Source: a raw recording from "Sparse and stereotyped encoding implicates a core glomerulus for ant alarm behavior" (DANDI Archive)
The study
The authors image odour-evoked calcium signals in the antennal lobe, the first smell centre of the brain, in living clonal raider ants (Ooceraea biroi). They ask how alarm pheromones are represented across glomeruli and how alike this is between individuals. Ants received alarm pheromones, general odorants or paraffin oil (negative control).

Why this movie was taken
It is one of many recordings in the unilateral alarm pheromone set, not chosen for what it shows. A worker 98-104 days into adulthood, expressing GCaMP6s in olfactory sensory neurons (ObirOrco-QF2, 15xQUAS-GCaMP6s), received the alarm pheromone 4-methyl-3-heptanone (12%) from 2.3 to 7.3 s. Right antennal lobe, two-photon; up is lateral, right is anterior, though the picture may be rotated or mirrored. Left panel: fluorescence, brighter when calcium rises in the axons, dim planes brightened. Right panel: largest dF/F among the planes against the first two volumes, black 0% or less to white +150%; falls are not shown, and movement or depth drift can cause speckle, patches or bright edges. Maximum projection of 8 of 33 planes, 15 µm apart (35-140 µm deep), so depth is lost. Sideways shifts were corrected per plane; bleaching was not. 40 volumes, about 1.2 s apart, 0-47.18 s; 0.385 µm per pixel.

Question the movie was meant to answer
Does fluorescence in the antennal lobe change around the odour pulse and, if so, where, when and for how long?

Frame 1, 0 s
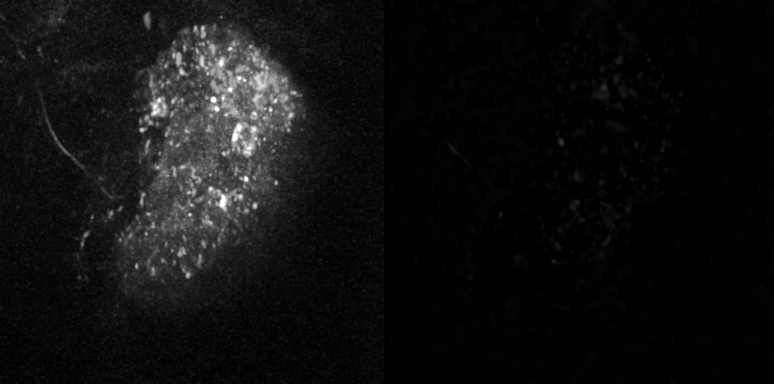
The axon terminals of the ant's olfactory sensory neurons fill this antennal lobe, and they are at rest, about two seconds before the alarm pheromone arrives. The neurons' cell bodies lie in the antenna, where odorant receptors paired with the co-receptor Orco open cation channels when they bind odour. The resulting spikes travel into the lobe, calcium enters the terminals, and transmitter passes the message to projection neurons and local interneurons. In insects generally, axons from neurons sharing a receptor converge on one glomerulus; clonal raider ants have about 500. GCaMP6s under Orco control therefore reports the sensory input to the glomeruli, not the output of the lobe. The experiment asks which glomeruli 4-methyl-3-heptanone recruits, and for how long.

Resting GCaMP6s fluorescence outlines the elongated lobe, with many bright puncta and a compact ring-like cluster near its anterior side, probably one glomerulus with dense terminals or higher resting calcium. A thin process posterior to the lobe may be a labelled fibre. The dF/F map holds only faint scattered flecks and no glomerulus-shaped rise. That is a weak test of quiet, because this volume is half of its own baseline; steady spontaneous firing would not show.

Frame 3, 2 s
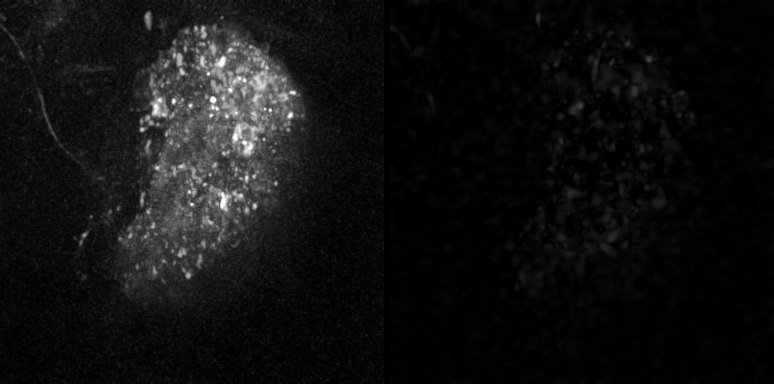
The sensory terminals show no clear glomerular response yet, although this volume falls right around the opening of the odour pulse. Odour still has to reach the antenna, bind receptors and drive spikes into the lobe, and GCaMP6s takes time to brighten, so little calcium signal may be expected within this one volume.

The faint dF/F increase is a mosaic of small flecks and soft patches spread over the lobe, with no glomerulus standing out. It most likely reflects the brain shifting slightly in depth: the posterior fibre now shows more of its lateral stretch while its end nearer the lobe fades, and the anterior ring-like cluster looks less open, as if a different slice of each were being sampled. Muscle activity or haemolymph pumping could cause such a shift. This is also the first volume outside the baseline, so more speckle is expected. A weak, early calcium rise beneath it cannot be excluded.

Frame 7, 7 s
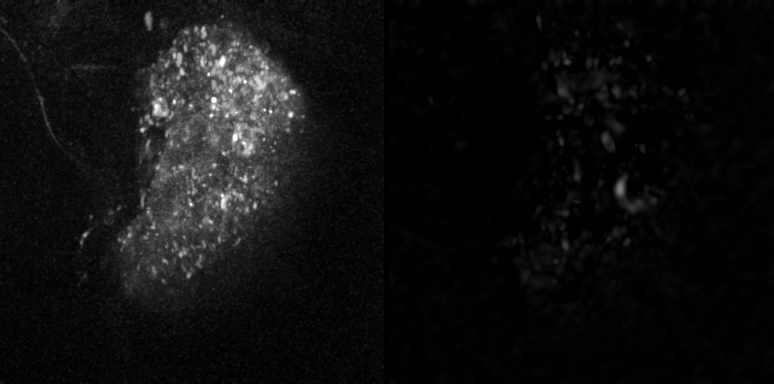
The sensory terminals may be starting to respond locally during the odour pulse. Medial to the ring-like cluster, a crescent about the size of a glomerulus's edge is barely hinted at by 5 s, is distinct at 6 s and is stronger at 7 s. If this is calcium, one receptor class is probably filling its terminals while the rest of the lobe stays largely unrecruited. In other Hymenoptera, sensory axons often end in a glomerulus's outer shell, which could explain a curved signal.

Drift remains a serious alternative. The crescent lags odour opening by about three seconds and has no obvious counterpart in raw fluorescence, while the posterior fibre has dimmed and a nearby thin process looks sharper, so a different depth is probably being sampled. A glomerular rim moving into focus would also look curved. Patches along the posterior edge, up from 4 s, are already fading by 7 s, with odour still on; they are more probably motion. Whether the crescent decays after odour ends will help separate the two.

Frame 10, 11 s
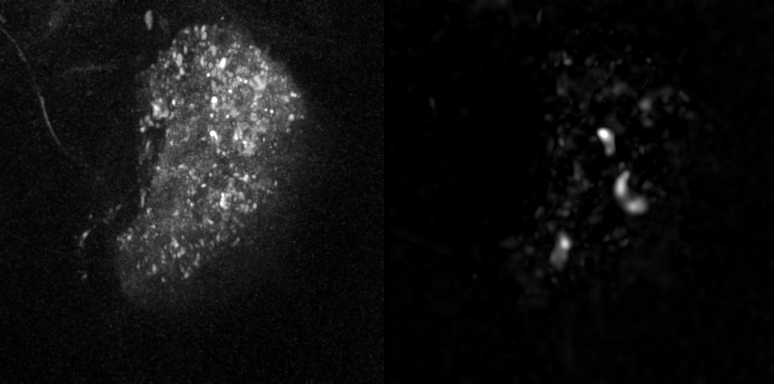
The sensory terminals are now responding in three restricted places, and the signal keeps building after the odour valve closes at 7.3 s. The crescent strengthens by 8 s, and its medial end fills further by 11 s. A second site, posterior and lateral to it, rises steeply from a faint patch at 7 s to the top of the dF/F scale by 10 s, with a new bright spot in raw fluorescence. A third, in the medial lobe, emerges at 8 s and is still growing at 11 s. A fourth, weaker patch just lateral to the ring-like cluster roughly doubles from 10 to 11 s, reaching about 40%, and may be a late, weak response.

This favours calcium entry over drift: compact sites climb together while the rest of the lobe averages under 5%. Probably a few receptor classes recognise 4-methyl-3-heptanone, each driving one glomerulus, though the number of sites need not equal the number of glomeruli. In other clonal raider ants this ketone drove a median of only two to four glomeruli, depending on age (PMC11265976). Lingering odour, continued firing and slow GCaMP6s kinetics could explain the late rise; receptor sensitivity might explain the staggered onsets. Decay remains untested.

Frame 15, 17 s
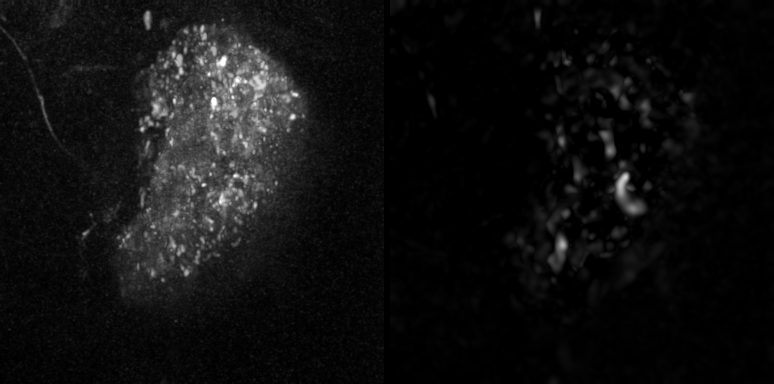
The responding sites are now parting ways: sensory terminals at the posterolateral site are clearing their calcium, while the crescent stays active about ten seconds after the odour valve closed. The posterolateral site falls steadily from 12 s to a little under half its peak at 17 s. Its bright lateral end loses about two thirds, and the matching spot in raw fluorescence shrinks with it, while its weaker medial end barely falls. The crescent dips slightly around 12-13 s, then holds near nine tenths of its peak. The medial site flickers but persists at about three quarters, and the patch lateral to the ring-like cluster also holds.

A fall at one site beside persistence at others argues against a lobe-wide cause such as bleaching. GCaMP6s decay alone probably cannot hold the crescent up this long, so lingering odour, prolonged firing or slow calcium clearance is likely. The crescent also began first, so its receptor may be more sensitive and keep responding as residual pheromone thins; this is a guess.

Drift is growing. The ring-like cluster has lost about a third of its raw fluorescence while the lobe lost 7%, a fall the dF/F map hides; its outline changes too, so it is probably leaving the imaged depths, although suppressed resting input cannot be excluded. The posterior fibre and a small body outside the lobe now register increases. Some of the crescent's persistence could therefore be a depth change.

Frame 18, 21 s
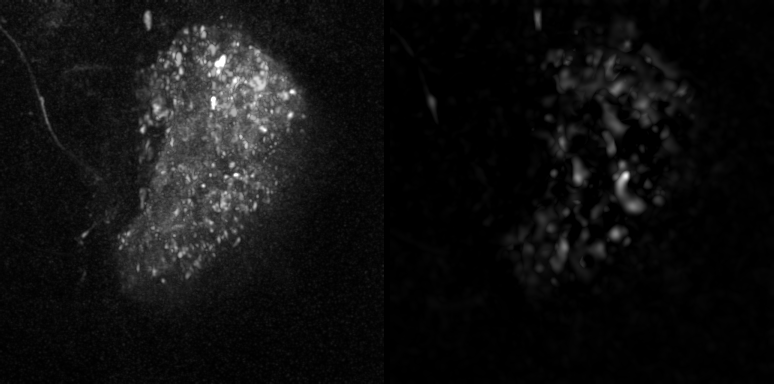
The medial sensory terminals now appear to be clearing their calcium too, though only about half their signal is gone 13 s after the valve closed. The medial site sinks from 17 to 21 s to about 55% of its peak; it stands out less partly because its neighbours have risen. The posterolateral site weakens further, to under a third. The crescent keeps its shape and about three quarters of its peak after a dip at 18-19 s, and the patch lateral to the ring-like cluster is still near its maximum. Sustained firing to residual pheromone or slow calcium clearance could explain the slower sites, but so could a bright rim that has settled into the imaged planes.

Meanwhile weak increases spread through the lateral lobe and medial end, and compact patches strengthen posterior and medial to the crescent. I would not call these newly recruited glomeruli: the posterior fibre brightens in dF/F along with them and can be followed farther toward the lobe in raw fluorescence, and the ring-like cluster has faded almost completely, so depth drift is the likelier cause. Weak, late activity cannot be excluded.

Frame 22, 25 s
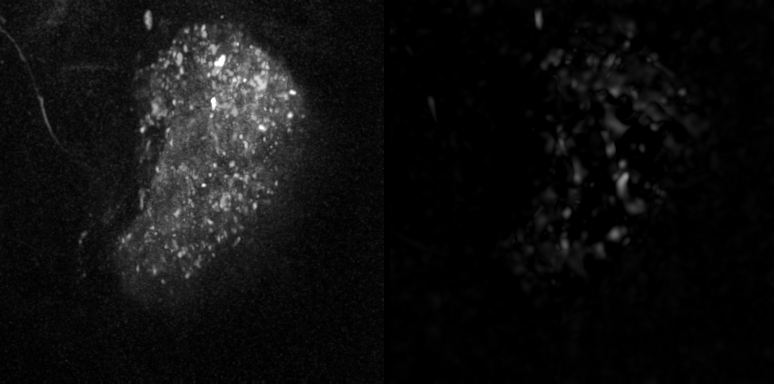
All the responding sensory terminals are now losing calcium, the crescent's included. It is nearly unchanged from 21 to 22 s, then steps down by 23 s, about 15 s after the odour valve closed, and is at less than half its peak by 25 s, its medial end fading more than its lateral end. The medial site falls over the same volumes to about a third of its peak, and the patch lateral to the ring-like cluster to about half, so the crescent lags the medial site by only a few seconds. Residual pheromone may be thinning below what these receptor classes detect, leaving pumps and exchangers to clear the terminals. The crescent's uneven fade might mean terminals within one glomerulus empty at different rates, or that two neighbouring structures form it.

Depth drift still contributes: most increases across the lobe are weaker at 25 s, and the fibre's stretch toward the lobe has dimmed. But at 24 s the patches posterior and lateral to the crescent flare together and drop back one volume later, while the crescent does not rebound. That supports motion for those patches and a partly separate, slow calcium decline in the crescent. A compact spot medial to it persists, its cause unresolved.

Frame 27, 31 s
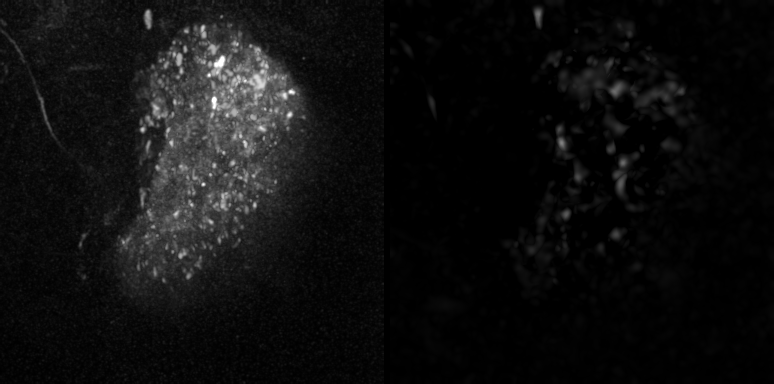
The crescent's sensory terminals are probably completing most of their calcium clearance, more than 20 s after the odour valve closed. The crescent recovers slightly at 27 s, then weakens from 28 s to a narrow streak by 30-31 s, and its medial end almost disappears. If one receptor class drives it, firing to residual pheromone has probably dwindled, with calcium removal outpacing entry. A slow fall over several volumes fits that better than an abrupt loss of focus, but the brief recovery shows that motion still modulates the signal.

The remaining increases look less like odour responses. The posterior patch and the soft patch lateral to the crescent both nearly vanish at 29 s and return at 30 s, as if one depth were lost and regained. The compact medial spot brightens at 30 s and drops at 31 s, which weakens the case for steady calcium there. Weak increases in the lateral lobe persist, without a clear new glomerular response.

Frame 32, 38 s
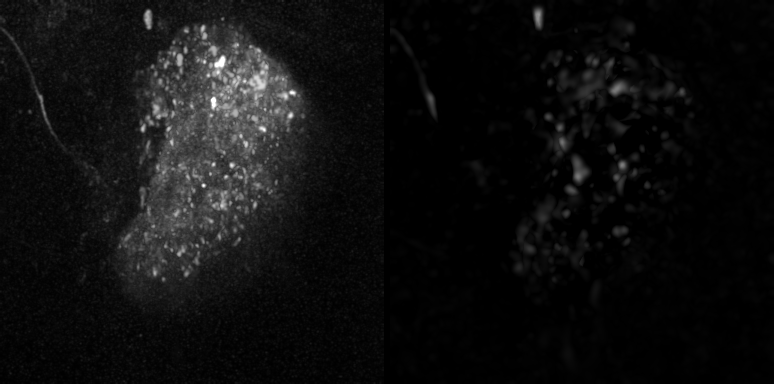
The crescent's sensory terminals have probably cleared nearly all their evoked calcium, about 30 s after the odour valve closed. The crescent holds through 33 s, then drops at 34 s and stays a faint sliver beside small flecks to 38 s. None of the three response sites still carries a clear signal, so this input to the lobe looks transient, though far longer than the 5 s pulse. The step at 34 s is abrupt, so a depth shift probably removed part of the last signal, and the exact end of calcium clearance cannot be timed.

The growing increases elsewhere probably do not mean a second wave of firing. The posterior fibre rises sharply in dF/F at 35 s and can be followed farther toward the lobe, while weak patches spread through the medial lobe. The wedge-shaped posterior patch brightens at 34 s, falls at 35 s and returns by 36 s, as expected if drift moves structures through the imaged planes. Weak late activity in that wedge remains possible.

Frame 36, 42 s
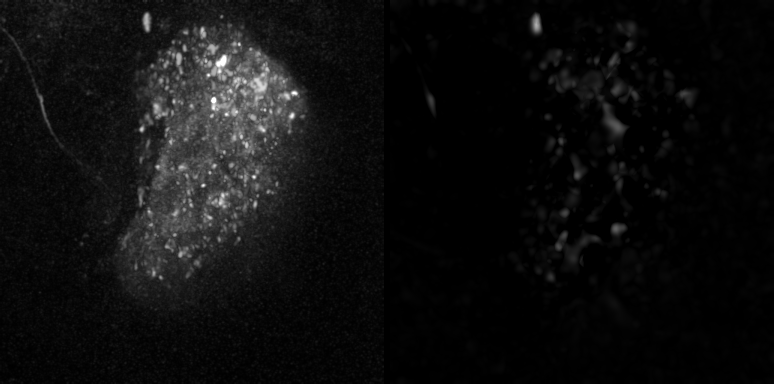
The evoked input appears to be over: the crescent's sensory terminals show no recovery, remaining a faint sliver through 42 s, about 35 s after the odour valve closed. Residual calcium there is now hard to separate from background change, and the posterolateral and medial sites do not recover convincingly either.

The soft patch lateral to the crescent flares at 39 s, fades through 41 s and partly returns at 42 s. A new burst of spikes in one receptor class could produce a single rise, but this patch has come and gone before without odour. At 42 s it strengthens while the posterior wedge weakens and the posterior fibre's dF/F streak shrinks, as expected if the brain shifts in depth and different structures enter and leave the imaged planes. Spontaneous firing cannot be excluded. The compact spot medial to the crescent loses nearly half its dF/F at 40 s and recovers at 41 s, while the soft patch is still fading. So brief a dip, without odour, is more probably movement through the imaged planes than calcium cleared and refilled, although the spot does not move in step with its neighbours.

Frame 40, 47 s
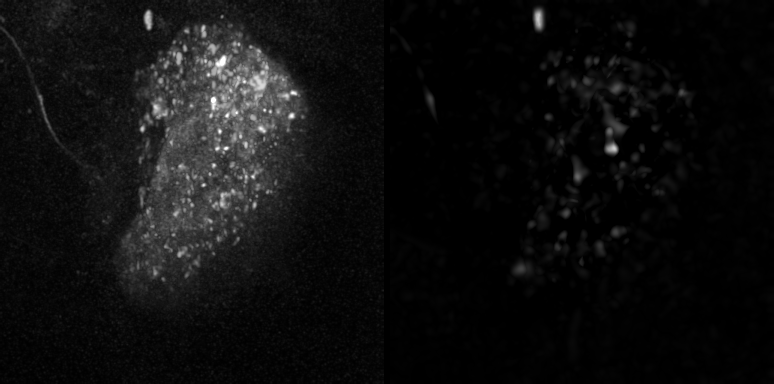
The evoked pattern does not visibly return as a whole before recording ends, almost 40 s after the odour valve closed: the crescent and the medial site stay at background. This ant's terminals gave a sparse, transient input that outlasted the pulse.

Most late changes probably come from motion. The soft patch and posterior wedge both nearly vanish at 44 s and return at 45 s, as they did at 29-30 s. At that return, a patch appears at the posterior-medial edge and persists, while a curved medial patch disappears and the compact spot loses two thirds of its dF/F. That shared step favours displacement there.

A two-lobed bright spot appears only at 47 s, over the medial end of the posterolateral response site, as strong there as the odour response was. The same terminals might have fired spontaneously. But raw fluorescence shows three sharp new puncta instead of the smooth evoked shape, the brightest now lies at the site's medial rather than lateral end, and other puncta across the lobe brighten in the same volume. Boutons shifted into an imaged plane are therefore at least as likely. With no later volume, its decay cannot be tested.

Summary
Olfactory sensory neurons carry odour-driven spikes from antenna to antennal lobe, where calcium entry into their terminals triggers transmitter release onto projection neurons and local interneurons. GCaMP6s reports this sensory input. Terminals showed no glomerulus-like rise at 0-2 s. During the 4-methyl-3-heptanone pulse, a crescent was hinted at by 5 s and distinct at 6 s. A posterolateral site rose from 7 s and a medial site from 8 s; all three were strong at 11 s, after the valve closed at 7.3 s, with a weaker patch lateral to the ring-like cluster. The posterolateral terminals fell below half their peak by 17 s, the medial ones by about 23 s and the crescent by 25 s; only a faint sliver of crescent remained after 34 s. A few receptor classes probably supplied this sparse input, with lingering odour, continued firing or slow calcium clearance prolonging it. Most widespread later increases, and the loss of over a third of the ring-like cluster's raw fluorescence by 21 s, probably came from depth drift, since the posterior fibre and a body outside the lobe also changed.

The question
Partly answered. Fluorescence rises in three restricted places, to means of about 60-80% at 11 s against under 5% in the rest of the lobe: the crescent from about 5-6 s, the posterolateral site from 7 s and the medial site from 8 s. A weaker fourth patch reaches about 40%. The 17 and 21 s frames show unequal decay, and 25-38 s the loss of what remained. Thus onset falls within or just after the pulse, and signals outlast it by roughly 10 s to more than 20 s. In a second recording of this ant with the same pheromone, a crescent and a medial site rose within about 4 µm of these positions and also outlasted the pulse, which supports calcium over drift there; the posterolateral response did not recur at its matching position, perhaps because the depth differed. Exact durations and glomerulus number stay uncertain because drift grows, depth is collapsed and only 8 of 33 planes appear. Falls are hidden in dF/F, and without a paraffin oil trial odour specificity is unproven.

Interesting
1. The posterolateral site clears well before the crescent and medial site, and the crescent outlasts the medial site by only a few seconds. Receptors might differ in sensitivity to residual pheromone, or terminals in calcium clearance. I am fairly confident of the first difference, less of the second, and not of the cause; drift may have prolonged the crescent. Varying concentration and pulse length while measuring odour at the antenna would help.

2. The crescent's medial end fades before its lateral end. It could be one glomerulus's outer shell with uneven terminals, or two neighbouring glomeruli. Confidence is low. Following single planes at finer depth spacing, with a neuropil stain, would separate these.

3. The two-lobed spot at 47 s overlies the medial end of the posterolateral site. The same terminals might have fired again without a new pulse, but its sharp separate puncta unlike the smooth evoked shape, and other puncta brightening in the same volume, make boutons moving into an imaged plane at least as likely. Confidence is low, from one volume. Longer recordings with a calcium-insensitive reference fluorophore, and paraffin trials, would test it.

